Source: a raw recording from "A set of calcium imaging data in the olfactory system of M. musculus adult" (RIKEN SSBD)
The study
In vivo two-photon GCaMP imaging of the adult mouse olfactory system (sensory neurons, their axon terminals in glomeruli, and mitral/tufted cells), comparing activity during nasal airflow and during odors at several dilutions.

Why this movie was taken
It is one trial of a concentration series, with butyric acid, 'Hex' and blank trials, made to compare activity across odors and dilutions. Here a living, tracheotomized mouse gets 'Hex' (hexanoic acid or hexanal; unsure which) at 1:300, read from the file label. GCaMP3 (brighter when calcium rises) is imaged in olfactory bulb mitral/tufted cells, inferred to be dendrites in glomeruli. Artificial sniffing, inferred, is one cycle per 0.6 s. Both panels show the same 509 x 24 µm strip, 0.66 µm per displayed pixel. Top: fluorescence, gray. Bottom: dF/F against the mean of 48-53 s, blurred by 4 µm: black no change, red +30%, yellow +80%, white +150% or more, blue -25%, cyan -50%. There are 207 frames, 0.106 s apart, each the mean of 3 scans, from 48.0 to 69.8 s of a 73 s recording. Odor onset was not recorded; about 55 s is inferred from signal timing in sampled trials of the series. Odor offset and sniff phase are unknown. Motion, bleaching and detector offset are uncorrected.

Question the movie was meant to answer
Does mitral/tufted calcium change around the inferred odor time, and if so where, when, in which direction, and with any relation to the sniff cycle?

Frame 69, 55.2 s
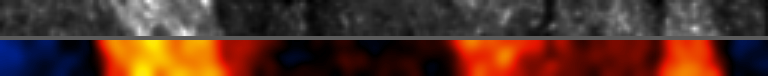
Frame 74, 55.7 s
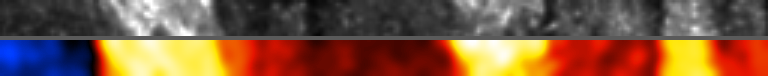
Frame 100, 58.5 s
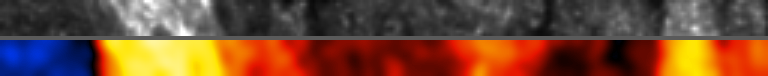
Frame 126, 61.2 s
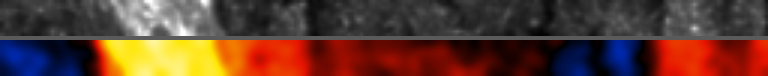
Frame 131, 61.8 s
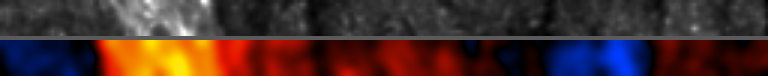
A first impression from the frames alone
One glomerulus starts late, peaks as high as any, fades during the odor, then becomes excited again after it. Seen: it starts about 0.1 s late, nears +120% at 55.9 s, falls to about +45% by 58.1 s and near baseline by 61.2 s while the first tuft is still strongly driven. It is slightly low around 62.3-62.9 s, then pulses up to about +35% through the end. Basis beyond this movie: the notes report slower fading at 1:2700 and faster at 1:100. Inference: concentration-dependent adaptation, depolarization block or growing inhibition silences a sensitive glomerulus, which regains drive as odor falls through its effective range. Falling odor re-entering the working range would predict the rebound without a special offset mechanism.

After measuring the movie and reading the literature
Glomerulus falls silent during odor, reawakens after it
In one mouse, in 3 of 3 opened trials of one odor, the output of one smell-processing unit surged and then faded while the odor was apparently on (almost to nothing at the two higher doses), and 1-3 seconds after the apparent odor end it began pulsing again with each artificial sniff; why is untested.

The decisive tests of cause (a record of odor concentration, imaging of sensory terminals, blocking inhibition, randomized dose order) cannot be run on these files. What follows is an observation on one glomerulus in one mouse, one trial per dose.

After the inferred odor onset its mitral/tufted dendrites reach +116%, fade to half by 58.2 s and to +11% by 60-61.2 s, while the first tuft is still at +91%. The sniff ripple fades with the mean, so drive is lost; the indicator is not merely saturated. From about 63.2 s it returns to a +25% plateau, pulsing with each sniff to the end of the excerpt. Onset and rebound maps match (r = 0.94), with a similar phase lag behind the first tuft. The 'late start' is under one frame.

Fade and return occur in 3 of 3 Hex trials, near-complete in 2. From 1:2700 through 1:300 to 1:100 the late-odor level falls (0.62, 0.11, 0.03) and the end level grows (0.11, 0.26, 0.36). Butyric acid gives a partial version; the blank gives none. Region choice, baseline window, surround subtraction, motion, three-scan averaging and color coding do not produce it. The excerpt does hide when the rebound ends, and dose follows trial order.

Several measurements limit the reading. Dip and recovery are not unique to this glomerulus. Deeper silencing goes with a larger return in 1 of 3 excited glomeruli: tuft 3 fades more with dose but its rise is flat, and tuft 1 climbs only after the weakest dose. With butyric acid this glomerulus ended equally high without being silenced. Rebound delay is mixed for the washout idea: 1:100 is 0.1-0.3 s later than 1:300, under one sniff, but the weakest dose is slowest.

I infer, at about 50%, that sensory drive to a strongly activated glomerulus adapts or is blocked and recovers while some odor lingers; the first tuft's raised, sniff-locked signal fits lingering drive. Washout through a working range and growing inhibition remain possible. Depolarization block of the dendrites fits poorly, since calcium falls to baseline. Far-left suppression lifts 1.5-3 s before the return, which weakens simple release from that inhibition.

The fade is known: PMC8059884 reports stronger adaptation and reduced sniff coupling of glutamate input at high concentration. OFF responses exist but differ (PMC3578271). What is left is the sniff-locked return of a faded glomerulus after the odor. I found no report of it, but the source paper could not be opened and its Figure 6/S6 may plot these trials.

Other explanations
Percentages are of the main cause.
1) Washout re-entering a blocked or inhibited working range (first reader), about 20%. Its prediction (later rebound after stronger odor) gave a mixed result. For: 1:100 is later than 1:300 by 0.1-0.3 s (63.37 against 63.16 s at dip +0.05; half-recovery 64.0 against 63.7 s), but this is under one 0.6 s sniff with one trial each. Against: the weakest dose was slowest (64.54 s at +0.05; half 64.6 s), though its incomplete fade makes it a poor test; and the late plateau does not decline within the excerpt.
2) Growing lateral or intraglomerular inhibition, then release, about 15%. For: far-left suppression tracks odor time, -0.11 / -0.16 / -0.17 with dose; surround-subtracted late-odor level goes below baseline at 1:100 (-0.15 to -0.19 of peak), although the surround itself responds, so this may be over-subtraction. Against: far-left suppression half-lifts at 61.5-61.8 s, 1.5-3 s before the middle returns; PMC8059884 finds mitral/tufted suppression usually mirrored in glutamate.
3) Active OFF response, about 5%. Against: sustained, ordinary phase.
4) Valve or airflow change, under 5%: other regions of the blank change at about 55.6-61.2 s, but the middle stays within 0.02-0.04 in cycle means. Flow-odor interaction untested.
5) Motion, focus, bleaching, saturation or display processing, under 3%.
Modifier: trial order (7 = 1:100, 8 = 1:300, 10 = 1:2700) or cumulative exposure could produce the dose ranking, about 15-20%; baseline brightness differs between early and late trials.

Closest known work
NEAREST: PMC8059884 (opened): glutamate onto mitral/tufted dendrites adapts more and loses inhalation coupling at higher concentration; in an awake example the most sensitive glomerulus adapts more; calcium and glutamate match. Same: fade, dose dependence, loss of sniff coupling. Left as new: only the sniff-locked return after the odor, which the passages I read do not describe.
PMC11908152 (opened in passages): non-monotonic increase-then-decrease with concentration in high-affinity mitral/tufted glomeruli, modelled with interglomerular inhibition; stated not to be rapid adaptation. Differs: here a fade within the odor plus a return.
PMC8474650 (opened in passages): mitral/tufted output adapts to repeated odor more than receptor-neuron input; time to recovery left open. Differs: repeated pulses.
PMC3578271 (opened in passages): OFF responses in 3% of juxtaglomerular cells and 2% of glomerular regions; rebound firing in some inhibited neurons. Differs: not an ON response that fades and returns.
PMC6768483 (opened in passages): lateral-bulb sensory glomeruli active post odor at 0.1% but not 1% heptanone; flow and vacuum tested. Differs: opposite dose trend.
PMC6397952 (opened in passages): mitral/tufted cells signalling concentration decrements sniff by sniff. Differs: brief steps, spikes.
PMC4672005 (opened): concentration and adaptation act similarly on mitral/tufted responses (abstract); no post-odor passage found. PMC4585128 (abstract only): habituation reflects reduced peripheral input. Lecoq et al. 2009 (peripheral adaptation at high concentration): not openable.

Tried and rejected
Gray-panel dF/F: same timing, amplitudes inflated (+300%) by the display offset, so the decoded color panel was used for amplitudes and the gray panel as an independent check in fractions of peak. Motion, duplicate frames, saturation: negative. Baseline-window, region and surround-subtraction artefacts: rejected for the rebound at all Hex doses. A shifted rebound phase: not found. Rebound scaling with silencing across glomeruli: not general (1 of 3), so the wider claim is dropped. Rebound delay against dose: mixed; my earlier statement that no delay was found is withdrawn. Butyric acid is a weaker comparison (7 px offset, shifts to 2 px, lower structure correlation). A wrong PMC id was opened by mistake and is not used.

